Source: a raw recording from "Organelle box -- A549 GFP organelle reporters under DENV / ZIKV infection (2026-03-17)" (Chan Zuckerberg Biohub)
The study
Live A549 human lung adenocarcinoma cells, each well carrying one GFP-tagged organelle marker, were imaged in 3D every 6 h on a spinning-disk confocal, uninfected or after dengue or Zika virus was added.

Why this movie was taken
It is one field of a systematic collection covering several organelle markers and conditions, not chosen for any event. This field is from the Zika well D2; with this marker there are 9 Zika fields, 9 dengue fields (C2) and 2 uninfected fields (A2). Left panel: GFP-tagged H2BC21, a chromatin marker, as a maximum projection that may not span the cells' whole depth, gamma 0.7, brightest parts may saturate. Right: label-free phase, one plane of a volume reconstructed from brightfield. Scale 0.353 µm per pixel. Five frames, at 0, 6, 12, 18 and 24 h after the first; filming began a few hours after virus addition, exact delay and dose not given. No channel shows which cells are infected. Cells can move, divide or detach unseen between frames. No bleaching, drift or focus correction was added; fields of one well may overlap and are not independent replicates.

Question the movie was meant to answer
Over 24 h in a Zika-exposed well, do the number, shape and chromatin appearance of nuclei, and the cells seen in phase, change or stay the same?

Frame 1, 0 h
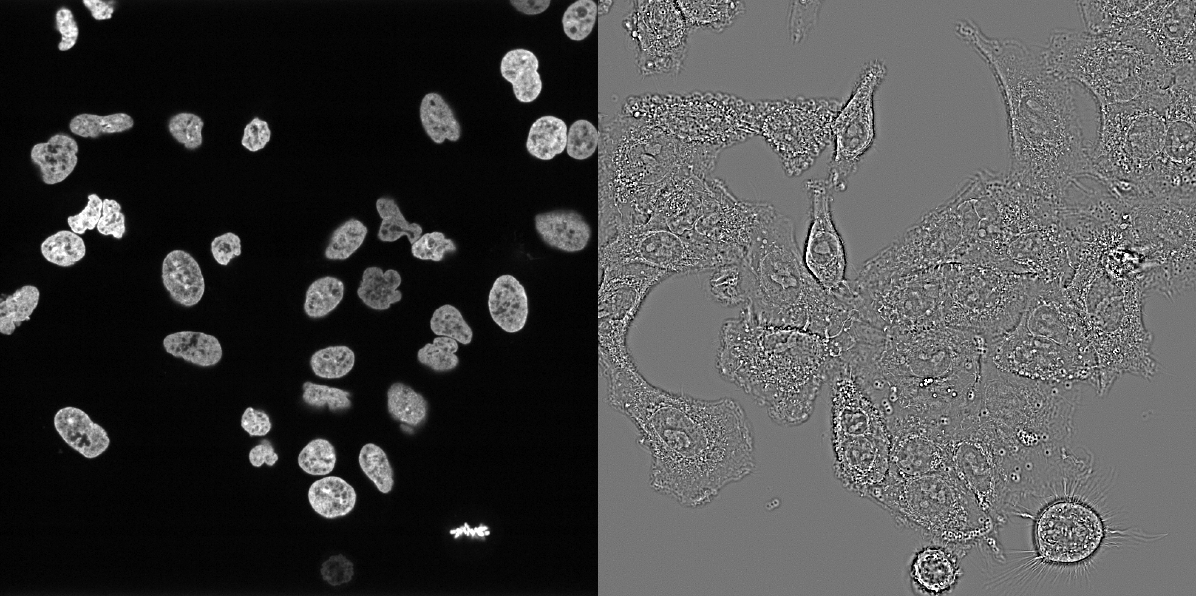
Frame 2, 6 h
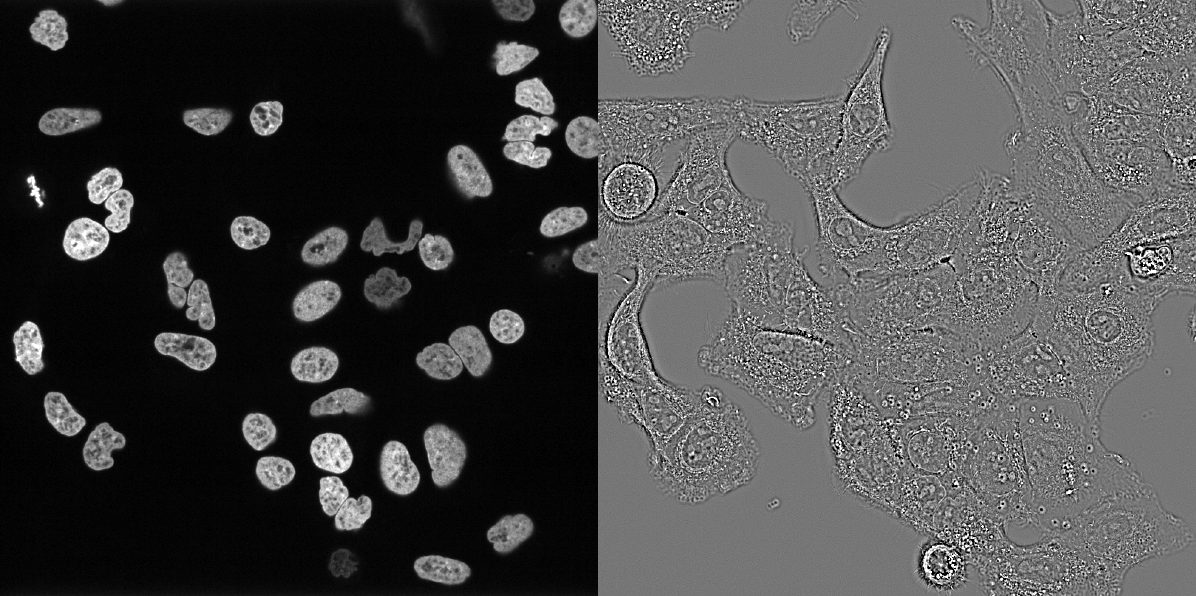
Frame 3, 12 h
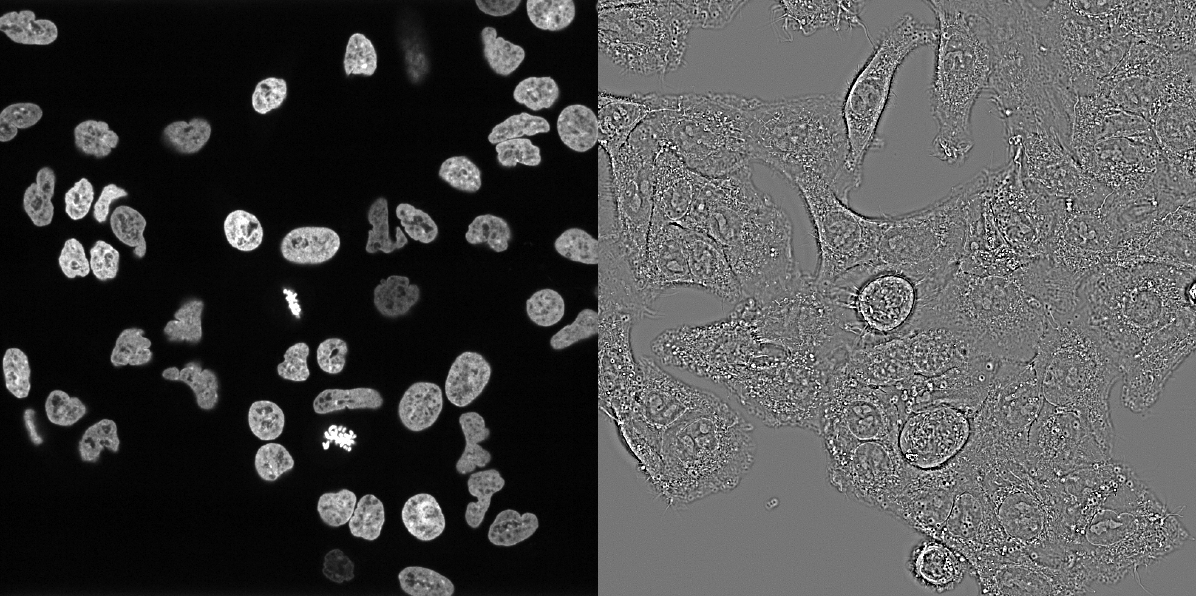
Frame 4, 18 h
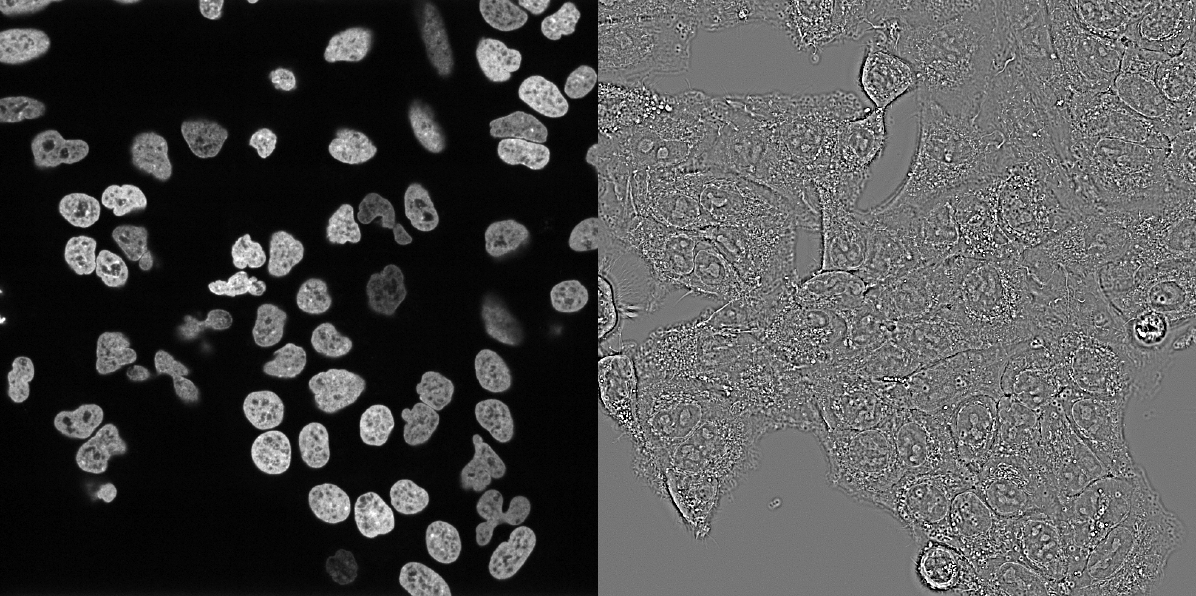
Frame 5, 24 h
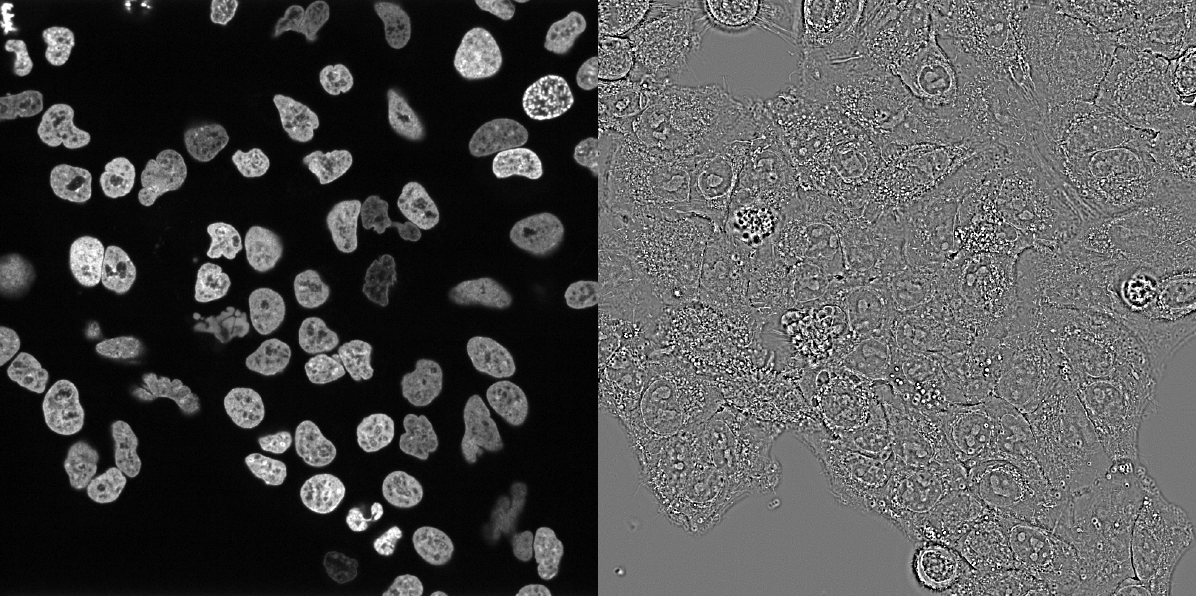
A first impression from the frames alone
Cytoplasmic vacuolation coincides with a dim, cracked nucleus lacking nucleolar holes. Seen: at 24 h a cluster of coarse round granules or vacuoles overlies a dim nucleus that looks split by dark clefts into smooth patches, with small separate bodies at its side. At 18 h the probable predecessor was a dumbbell with ordinary texture and no comparable granule cluster was evident. Known: Zika can cause ER-derived vacuolation and paraptosis-like death (PMC6971992). Inference: expanding vacuoles may press into and cleave the nucleus, making the clefts negative imprints of vacuoles rather than fragmentation. Apoptotic fragmentation is less favoured because the pieces are dim rather than bright.

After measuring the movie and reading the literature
Nucleus breaks into smooth lobes beneath coarse granules
In one cell of a Zika-exposed well, a two-lobed nucleus was replaced within six hours by smooth pieces split by thin dark lines while the cell became coarsely granular, which looks more like a shrinking, blebbing, dying cell than a nucleus cut up by fluid-filled vacuoles, although no death or infection marker was imaged.

What would settle this cannot be run: there is no death marker, no infection marker, no ER marker, no 3D stack and no later frame. The case rests on 1 cell in 1 of 6 movies.

The event itself is real. At 24 h a cell left of centre carries a coarse phase cluster, and its H2B signal is split into smooth lobes by thin dark lines, with small bodies at the left. Coarse phase energy rises from 19.6 at 18 h to 33.5. The likely predecessor, matched by position alone, is a two-lobed nucleus beside a finer granule field.

Several parts of the first description need correction. The nucleus was already equally dim at 18 h, so dimness says little against apoptosis. A broad H2B-poor patch persists. And most of the cluster, 67-77%, lies off the nucleus, though it covers about half of it.

The first reader asked whether clefts match phase structures. In this plane they do: phase is 43 grey levels brighter in the darkest fifth of the nucleus than in the brightest, and 0 of 508 other nuclei reach 40. The scale-free correlation is less striking, since 2 of 51 nuclei exceed it. The sign is wrong for watery vacuoles: 53 of 57 large H2B holes, probably dense nucleoli, are bright in this contrast, and so are the clefts. That is inference, because phase is background-subtracted and a single plane while GFP is a projection; lobes at different heights could overlap.

Rim lobes, streaks resembling retraction fibres, and H2B pieces in rim lobes fit the contraction, blebbing and nuclear break-up of apoptotic execution (PMC8508646). I put this at about 50%. Measurements against it: no condensed chromatin, nuclear area did not shrink, summed H2B did not fall, and the smoothness was seen but not confirmed by the texture index. A lobulated nucleus in a stressed live cell therefore remains a serious rival at 27%; a scalloped neighbour has no coarse cluster. Vacuoles cleaving the nucleus get 10%.

Zika's role is untested. The combination is absent from 5 other movies, including 2 Zika fields, while 1 uninfected cell has a coarse granular cytoplasm with a dim two-lobed nucleus. Zika vacuolation with altered nuclei is published (PMC7508361), and wild-type A549 showed no clear Zika-induced death in one study (PMC7349056). The record has no paper.

As it stands this is one probably dying cell of a familiar kind. Minute-scale imaging with caspase-3, ER-lumen and lamin markers in 3D, and a viral stain at the end, would decide it.

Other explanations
1. Pre-existing nuclear lobulation, with lobes packed together and thin cytoplasm or folded envelope between them, in a stressed or contracted live cell; about 27%. For: predecessor a dumbbell; neighbour scalloped without a coarse cluster; clefts thin and phase-bright; no condensation or shrinkage. Against: small detached bodies, abrupt phase change in one interval.
2. Zika ER vacuoles pressing into the nucleus (first reader's); about 10%. For: grains and clefts appear in the same interval; clefts align with phase structure more strongly than in any of 508 other nuclei. Against: clefts are phase-bright; in this contrast 53 of 57 large H2B holes, probably dense nucleoli, are also bright (median +14), so a watery vacuole would be expected dark; about two-thirds or more of the cluster is off the nucleus; no infection marker. Needed but impossible here: 3D match of clefts with vacuoles, ER-lumen marker, lamin, viral stain.
3. Coarse dead material or a second cell lying over a lobed nucleus; about 9%. For: 2 coarse bodies with almost no H2B in the same frame. Against: cleft/phase alignment within one pixel.
4. Multilobed nucleus after faulty division; about 4%. For: divisions nearby. Against: no mitosis seen in this cell (could be missed in 6 h); does not explain the coarse cluster.

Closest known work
Nearest opened, for the favoured reading: PMC8508646, a review of nuclear blebbing and fragmentation in apoptosis through caspases and actomyosin. Same: blebbing cell with nuclear break-up. Differs: not Zika, no H2B in this setting. Nothing of substance is left as new.
Nearest opened, for the vacuole reading: PMC7508361, Zika-infected myoblasts at 48 h with strong vacuolation and 'nuclear alterations' by EM, TUNEL-negative. Same: vacuoles plus altered nuclei. Differs: cell type, fixed EM, infection known. Left as new, if true: vacuoles cleaving the chromatin.
PMC6971992 (opened): review of Zika and the ER citing ER-derived vacuolation and paraptosis-like death (Monel 2017). Passages read do not describe a cleaved nucleus.
PMC7349056 (opened): A549 with Zika; wild-type cells showed no clear death or PARP cleavage, RIG-I knockouts did at about 4 days. Argues against widespread Zika killing here, does not exclude one cell.
PMC5470047 (Monel 2017): tried, not in the open collection, so not read. PMC7697661: not opened, abstract only, vacuoles and TRAIL-mediated apoptosis in Zika-infected neural progenitors.

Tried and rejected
Texture index (high-pass SD over mean): target at 28th percentile, did not detect the smoothness seen by eye; not used. Absolute phase against H2B: 0.10, not above null. Signed correlation: -0.42, not unique (2 of 51 nuclei more negative). Small-hole contrast as a control for phase sign is weak (median +5.7, 61% positive); restricting to large holes gave 53 of 57 bright. Solidity screen mixed the target and neighbour with lobed, edge, ring-like and out-of-focus objects; no rate per condition claimed. Coarse-phase peaks are dominated by rounded, mitotic and edge cells; the target is about 21st. Misregistration rejected.
Excerpting and projection: phase is one plane and GFP a maximum projection, so overlap in the image need not be contact in 3D; lobes at different heights, overlapping in projection, could give apparent plates, though maximum projection tends to fill rather than create dark lines. The 6 h interval hides the order of events. Gamma 0.7 was undone for brightness.

